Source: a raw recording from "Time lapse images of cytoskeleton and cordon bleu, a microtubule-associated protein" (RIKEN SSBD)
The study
The authors ask how microtubules affect condensate formation and actin assembly by the actin nucleator Cobl (cordon-bleu) at epithelial junctions. The collection combines live-cell confocal time lapses and FRAP with cell-free assays using purified proteins.

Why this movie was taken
It is a photobleaching (FRAP) recording of a membrane-associated Cobl condensate in one live human HEK293 cell overexpressing EGFP-tagged full-length mouse Cobl. Grey is EGFP-Cobl, the only label; membrane and cytoskeleton are not marked. Laser-scanning confocal, single panel, 39 frames set 5 s apart, 0 to about 216 s. Frames 1 and 2 are pre-bleach; between frames 2 and 3 a 3.3 x 3.4 µm box, centred about 50% across and 44% down, was bleached at 488 nm. The bleach step probably added about 26 s (inferred; no per-frame times). The field is 5.2 x 7.0 µm, 0.0119 µm per pixel after 2x enlargement, lightly smoothed, at one fixed contrast (gamma 0.8). There is no drift correction, so movement of the cell or condensate can shift the signal relative to the bleached box.

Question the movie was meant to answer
After bleaching, does EGFP-Cobl fluorescence in the condensate change over the recording, and if so how fast, how far and where?

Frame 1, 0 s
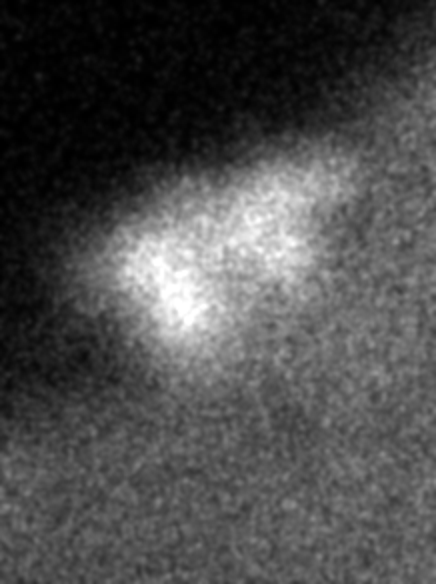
EGFP-Cobl is concentrated in a condensate roughly 3 µm long at the margin of this HEK293 cell, where it borders a nearly signal-free exterior. A dimmer, diffuse pool fills the adjoining cytoplasm. From other work, Cobl uses its C-terminal WH2 domains to bind actin monomers and promote filament nucleation, while its other regions bind partners that can recruit it to membranes. Such multivalent binding could hold many Cobl molecules together, although overexpression probably favours this. Neither actin nor microtubules are labelled, so whether this patch is building filaments cannot be seen.

Before bleaching, the condensate is uneven: a dense inner lobe and a broader lobe along the margin are joined by a less concentrated bridge. It is therefore not a single rounded droplet; membrane geometry, attachment to cytoskeleton or incomplete fusion of two assemblies could each explain this, as could membrane folding or cell thickness.

The bleach will darken most of the condensate, leaving unbleached Cobl mainly in the cytoplasm and at the condensate's fringes. Return of signal would mean that Cobl molecules exchange with these pools; persistent loss would point to tightly held molecules or a depleted supply. One frame shows where Cobl accumulates, but not how mobile it is.

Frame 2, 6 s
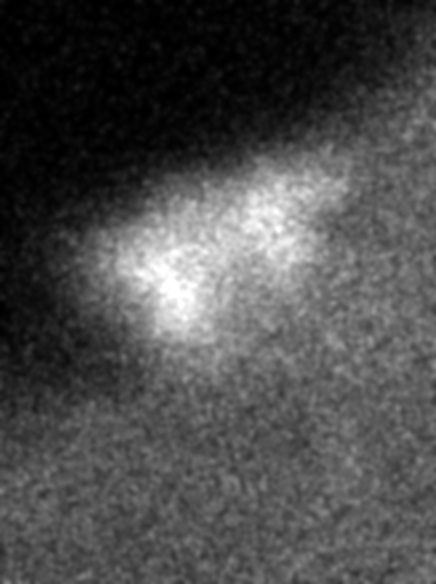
The Cobl condensate holds steady over these 6 s before the bleach: the dense inner lobe, the broader lobe along the margin and the dimmer bridge all persist, at similar brightness against the cytoplasmic pool. The fine-grained differences inside the lobes are no larger than detector noise, and the slight shift in the inner lobe's outline could come from small cell movement or noise, so neither shows Cobl rearranging.

A stable outline does not mean that the molecules are fixed. Cobl could be entering and leaving at equal rates without changing the total, which is the ambiguity bleaching is designed to resolve. The uneven shape survives this interval, so the lobes are not visibly fusing or rounding up; slow relaxation, membrane attachment or a cytoskeletal scaffold could each explain that, and 6 s is too short to choose. The pair provides a consistent baseline, with little fading from imaging itself, for judging any later recovery.

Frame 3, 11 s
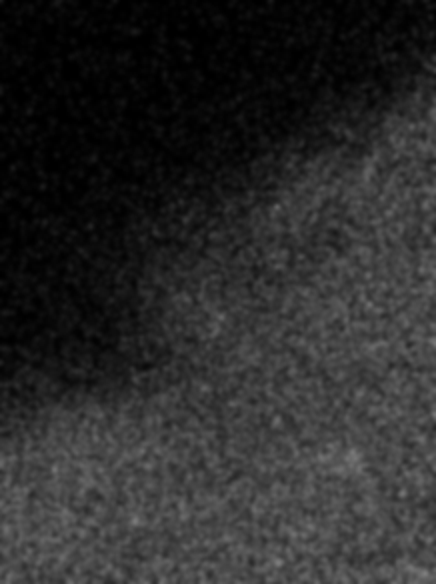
The bleach has destroyed most of the EGFP fluorescence in the condensate, but the Cobl itself probably remains there, now dark. Both lobes and the bridge drop below cytoplasmic brightness, with only a faint trace of the inner lobe. Dissolution or drift out of focus could also remove signal, but the loss matches the bleach step.

The diffuse Cobl pool behaves differently. It has only partly mixed: there is no sharp edge at the box, but cytoplasm just inside is still roughly 15% dimmer than just outside and darkens further toward the condensate. The pool outside the box has also lost nearly a fifth of its signal, so bleached and fluorescent soluble Cobl have clearly been exchanging across the boundary. The true gap may be about 30 s rather than 5 s, so mixing that is still incomplete would be slow for a freely diffusing small protein; large complexes, passing binding or the narrow cell corner could each hold it back.

Cobl in the condensate has evidently not been replaced that quickly, so binding probably slows its exchange. The fringe I expected to stay unbleached is also mostly dark, leaving the cytoplasm as the main supply of fluorescent Cobl. The cell edge outside the box now lies about 0.3 µm further in than before bleaching, so the cell or focus shifted slightly during the pause.

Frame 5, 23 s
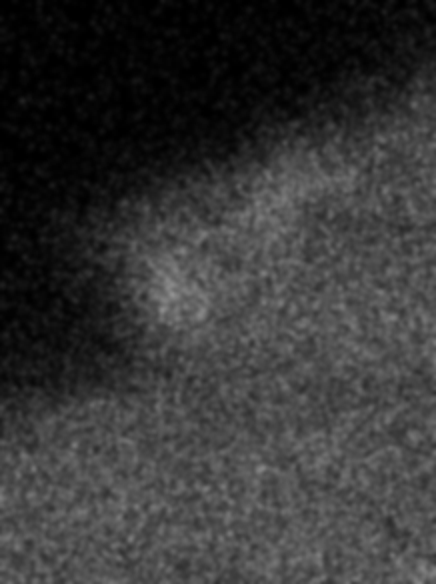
The condensate is taking up fluorescent Cobl again, so at least some of its molecules exchange with the surrounding pool within tens of seconds. The inner lobe emerges faintly by 17 s, and by 23 s it stands about a third above the cytoplasm and the broader lobe about a fifth, while the bridge only matches the cytoplasm. Diffusive mixing alone would only level the signal with the cytoplasm. The excess therefore suggests that incoming Cobl binds sites in the assembly, probably vacated as bleached molecules leave. The diffuse pool itself regains over half of the signal it lost at the bleach, so fluorescent Cobl is also arriving from the rest of the cell.

The inner lobe leads, with no bright front visibly crossing from the cytoplasmic side. In other condensates, supply through the dilute pool, attachment, and movement inside the dense phase can each limit exchange (PMC13645380), and the noise here is too great to choose; supply from above or below the focal plane is also possible. The two-lobed layout begins to return, so whatever organises it survived the bleach. The inner lobe appears slightly nearer the margin than its faint earlier trace, through either local movement or refilling of its outer side.

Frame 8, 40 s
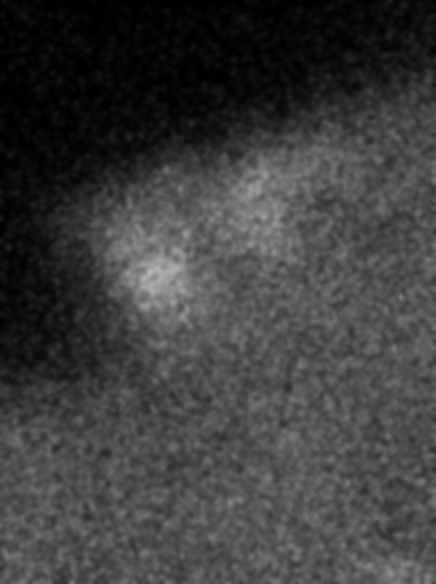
The condensate keeps taking up fluorescent Cobl, and its excess over the cytoplasm is clearly larger than at 23 s with no evident plateau yet. Exchange is therefore ongoing over tens of seconds, much slower than free diffusion across this distance, which fits repeated binding and release holding molecules back. The inner lobe gains most and has regained about 40% of its original excess, the broader lobe about 30%, and the bridge only about 15%. The bridge was nearly as rich in Cobl as the lobes before bleaching, so fewer binding sites alone do not explain why it stays dim; slower exchange there, a later supply or a change in the assembly's shape could. The cytoplasmic pool shows no matching depletion, as expected if it is large compared with the condensate.

Both lobes also shift a few tenths of a micrometre outward, and the nearby cell margin moves with them. This favours movement over the refilling of an outer side that I suggested at 23 s. The condensate probably rides with the cell edge, but that alone does not show membrane attachment, and movement or slight refocusing could account for part of the brightening.

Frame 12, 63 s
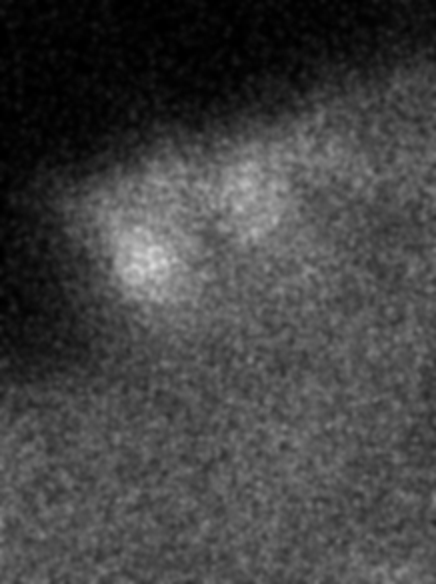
The condensate is still exchanging bleached Cobl for fluorescent Cobl, but the gains are smaller than those between 23 and 40 s. Both lobes brighten steadily: the inner lobe reaches about 55% of its original excess and the broader lobe a little over 40%. This slowing suggests that fewer sites still hold bleached Cobl that can readily leave. It is not a plateau, and the diffuse pool again shows no clear depletion.

The lobes become more distinct because their dense regions refill while the region between them lags, with only about a quarter of the bridge's original excess regained. Their centres are about 1.4 µm apart, compared with about 1.3 µm before the bleach, so they are not fusing and the assembly may be slightly stretched. Cobl can therefore turn over within an arrangement that lasts, perhaps one imposed by membrane or a cytoskeletal scaffold, although slow relaxation remains possible.

The lobes shift outward by another roughly 0.2 µm and the cell margin advances too, which strengthens the case for shared movement. Some of the brightening could still come from a change in focus.

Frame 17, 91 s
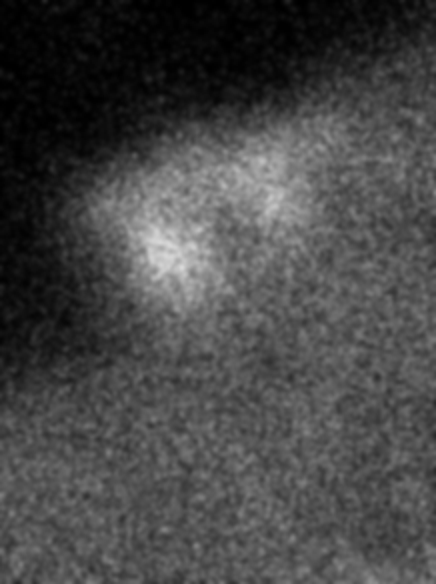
The condensate is still replacing bleached Cobl in every part, more slowly than in the first minute. The inner lobe climbs to about 65% of its original excess over the cytoplasm and the broader lobe to just over half. The bridge nearest the margin is fuller too, though at about 40% it remains furthest behind, so the assembly looks like an arch around a dim cytoplasmic notch. Most readily exchanging sites in the inner lobe may now be renewed while the rest follow, although delivery of additional Cobl or a focus change could also enlarge the signal.

Both lobes move about 0.25 µm gradually over these 28 s, in a new direction: they slide along the cell's edge, away from the corner beside the inner lobe, instead of back inward. That corner draws back by about 0.1 µm, while the edge alongside the broader lobe and beyond still advances by a similar amount. Their spacing remains near 1.4 µm, so this is probably a connected assembly carried by the changing shape or position of the cell corner, rather than lobes moving independently. The persistent notch again shows turnover without visible rounding up. The movement makes small local gains unreliable, so a plateau still cannot be called.

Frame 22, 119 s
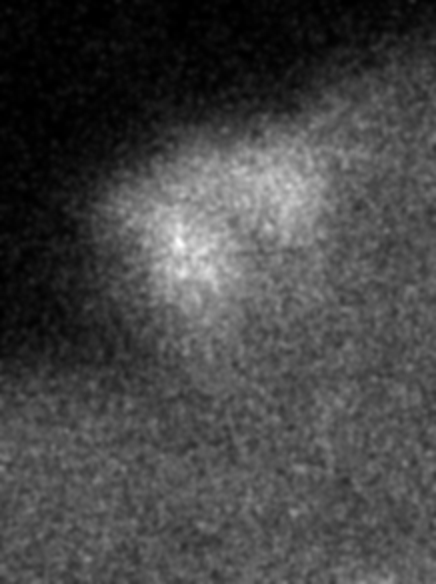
The condensate is still exchanging Cobl, but the gain has shifted from the inner lobe to the broader lobe and the bridge along the margin. The inner lobe's brightness varies only within the frame-to-frame noise after about 102 s, while the broader lobe's excess over the cytoplasm grows by about a fifth and the bridge's by about a third, making the arch more continuous. The inner lobe's readily exchanging sites may therefore be nearly refilled, with the remainder catching up more slowly. A level signal does not prove completion, because tightly held, bleached Cobl would stay dark.

The inner lobe slides about 0.25 µm further from the cell corner, which draws back by a similar distance, while the broader lobe moves only about 0.15 µm and the edge beside it hardly shifts. The centres are therefore now about 1.3 µm apart, compared with 1.4 µm at 91 s, and the cytoplasmic notch between them is shallower. The assembly is not moving as a perfectly rigid body: compression by the withdrawing corner, slow relaxation or a tilt could each bring the lobes together. Both lobes remain distinct, so fusion cannot be claimed.

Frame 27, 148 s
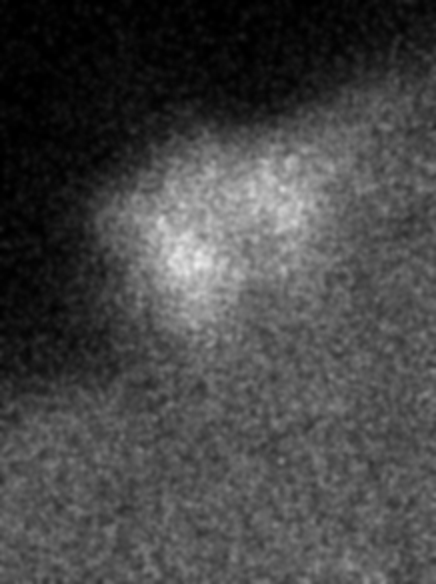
The condensate's inner lobe has reached a steady level, suggesting that most of its readily exchanging sites already hold fluorescent Cobl. The broader lobe still creeps upward, averaging roughly 10% more excess than in the previous half-minute, so it is close to a plateau but not quite there. A slower exchanging fraction could still be hidden by noise, so this is a near-plateau rather than a proven endpoint.

The clearer change lies between the lobes, where the bridge keeps filling and the cytoplasmic notch becomes gradually shallower, so the arch looks more like a continuous patch. The lobes are only slightly closer than at 119 s, but at about 1.25 µm their spacing has come down by roughly 0.15 µm since 91 s, back to its value before the bleach. Cobl probably continues to bind in this sparse region, while the closing of the lobes could fill it too; tilting or refocusing of the assembly could look similar. Two separate peaks remain, so this is not completed fusion.

The lobes and the nearby margin move inward together by only about 0.1 µm, so the assembly still appears to travel with the cell edge.

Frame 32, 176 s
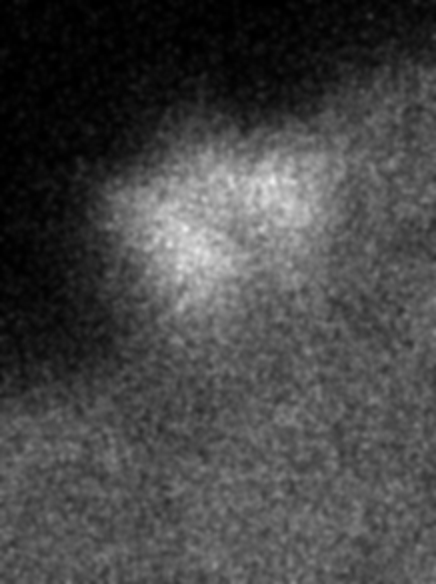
The condensate has settled into a near-steady state, in which Cobl entering and leaving probably roughly balance in fluorescent signal. The inner lobe does not gain over these 28 s, and its peak, slightly lower and more spread out at the end, stays within its usual frame-to-frame variation; the broader lobe rises by only a few percent. This supports the near-plateau suggested at 148 s, though a slowly exchanging fraction could still be hidden.

The dim gap between the lobes remains visible and no longer fills. A gap was also present before the bleach, only slightly shallower, so its levelling now suggests that this late-filling region is also nearing the end of its recovery. The two-lobed layout thus persists while its molecules turn over, with no visible fusion or rounding.

The inward drift has stopped. The inner lobe moves back outward by roughly 0.15 µm over the interval, while the broader lobe barely shifts, so their spacing is now about 1.2 µm, some 0.2 µm less than at 63–91 s. The nearby edge advances by 0.1 µm at most. Cell-edge movement alone therefore does not explain the change, and slight deformation or tilt of the assembly is likely.

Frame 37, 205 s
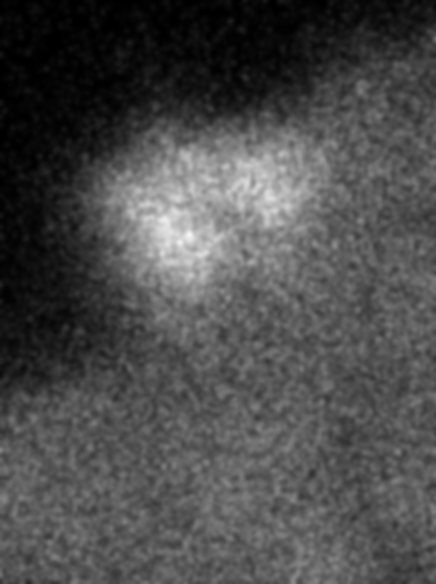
The condensate stays near its exchange plateau, with Cobl probably arriving and leaving at similar rates. The inner lobe is somewhat more compact and brighter than at 176 s, but the diffuse pool also brightens by about 5%, and the ratio of condensate to cytoplasm hardly changes; a small focus shift or cell movement would affect both in this way. A bright point in the broader lobe at 199 s does not last, so there is no clear renewed recovery. A tightly bound, still-dark fraction remains possible, because a plateau shows that net recovery has slowed, not that every molecule has exchanged.

The gap between the lobes keeps about the same depth relative to them, apart from frame-to-frame variation, so the Cobl that entered this region earlier has not been lost. The inner lobe drifts outward by about 0.25 µm and the broader lobe by about 0.2 µm, as the nearby margin also advances by roughly 0.2 µm. Their spacing hardly changes from 1.2 µm. Shared cell-edge movement is therefore the simplest explanation for this interval, although the narrowing seen up to 176 s is not reversed.

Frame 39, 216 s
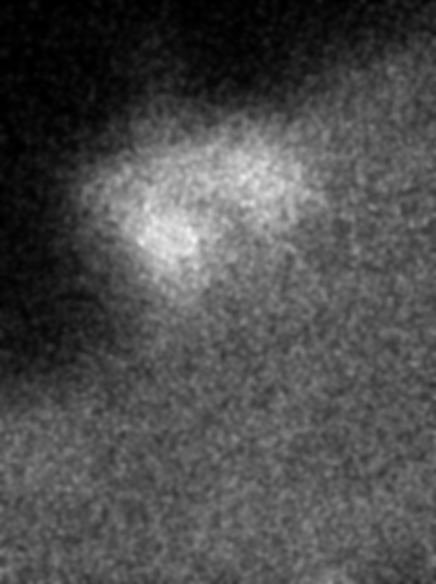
The condensate ends the recording near its exchange plateau, with fluorescent Cobl probably arriving about as fast as it leaves or fades from imaging. The inner lobe is brighter and more compact at 210 and 216 s than at any earlier time after the bleach, by roughly 5%, but two frames with the cell edge still moving cannot separate further binding from a focus change. The broader lobe rises by only about 3% and the cytoplasmic pool holds steady, and movement is about 0.1 µm or less.

Over the whole movie, every part refills but not together: the inner lobe gains half of its final recovery in about 20–25 s after the first signs of return, the broader lobe in about 35 s, and the bridge in about 50 s. All are near a plateau by about 150 s. Both lobes end with roughly 70–75% of their original excess over the cytoplasm, the bridge with about 60%, so much of the Cobl is exchangeable, probably through repeated binding and release. The lobes draw about 0.2 µm closer between 63–91 s and the end but neither fuse nor round up. That suits a membrane or cytoskeletal scaffold, but a viscous assembly relaxing slowly is also possible. These figures are not corrected for focus, shape change or fading, so they are not a true mobile fraction, and the role of microtubules or actin cannot be judged here.

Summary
EGFP-Cobl, an actin nucleator, is held in a two-lobed condensate at the cell margin, beside a dimmer cytoplasmic pool. Its layout is stable over the two pre-bleach frames (0–6 s). By 11 s, bleaching has darkened the condensate, while soluble Cobl has already mixed across the box, though not completely. Both lobes rise above the cytoplasm by 23 s, the inner lobe ahead. This excess suggests that fluorescent Cobl binds within the assembly as bleached molecules leave, and repeated binding and release probably makes exchange slower than diffusion. The inner lobe refills strongly to about 63 s and levels off by about 102 s; the broader lobe and especially the bridge between them fill later. All are near a plateau by about 148 s and stay there, apart from a slight late brightening, to 216 s. The condensate shifts with the cell corner: outward to 63 s, then along the edge away from the withdrawing corner to about 119 s, slightly inward to 148 s, then outward again. The lobes draw about 0.2 µm closer, from about 1.4 to 1.2 µm, but neither fuse nor round up, so their arrangement outlasts many of their molecules. Actin assembly and microtubules are not visible.

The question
The movie answers partly. Fluorescence clearly returns: it is nearly absent at 11 s, visible in both lobes at 23 s, much stronger by 91 s and near-steady from 148 to 216 s. Counted from the first return of signal, half of the final recovery takes about 20–25 s in the inner lobe, 35 s in the broader lobe and 50 s in the bridge; the uncertain bleach delay and frame times make these approximate. Recovery is substantial but incomplete: at the end both lobes hold roughly 70–75% of their original excess over the cytoplasm, and the bridge about 60%. A tightly bound fraction, loss of fluorescent supply or focus change could explain the shortfall; the diffuse pool itself returns to about its starting level. The inner lobe leads and the region between the lobes lags, with no visible front moving in from the cytoplasm. Movement, shape change and lack of correction leave the true mobile fraction unmeasured.

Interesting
1. The two-lobed layout survives turnover (0, 91 and 216 s). A membrane or cytoskeletal scaffold could set it, or a viscous assembly could relax slowly. Confidence is high for persistence, low for cause. Membrane, actin and microtubule markers, with latrunculin or nocodazole, would test this.

2. The two lobes end at a similar fraction of their starting excess, but the bridge lags (about 15% at 40 s and 40% at 91 s, compared with 40% and 65% in the inner lobe), although it was nearly as rich in Cobl before bleaching. It may exchange more slowly or be supplied later, or the assembly may have been stretched or tilted there early on. Confidence is moderate for the lag, low for cause. Tracked three-dimensional FRAP of each region in several cells would test this.

3. The condensate travels with the cell corner, but not as a rigid body: its lobes are about 1.3 µm apart before the bleach, 1.4 µm at 40–91 s and 1.2 µm from about 176 s. It may be coupled to membrane or cortex and squeezed as the corner withdraws, or be simply carried by the cell while it tilts. Confidence is moderate for shared movement and for narrowing, low for attachment. A membrane marker and independent cytoplasmic landmarks, imaged in three dimensions, would separate these.

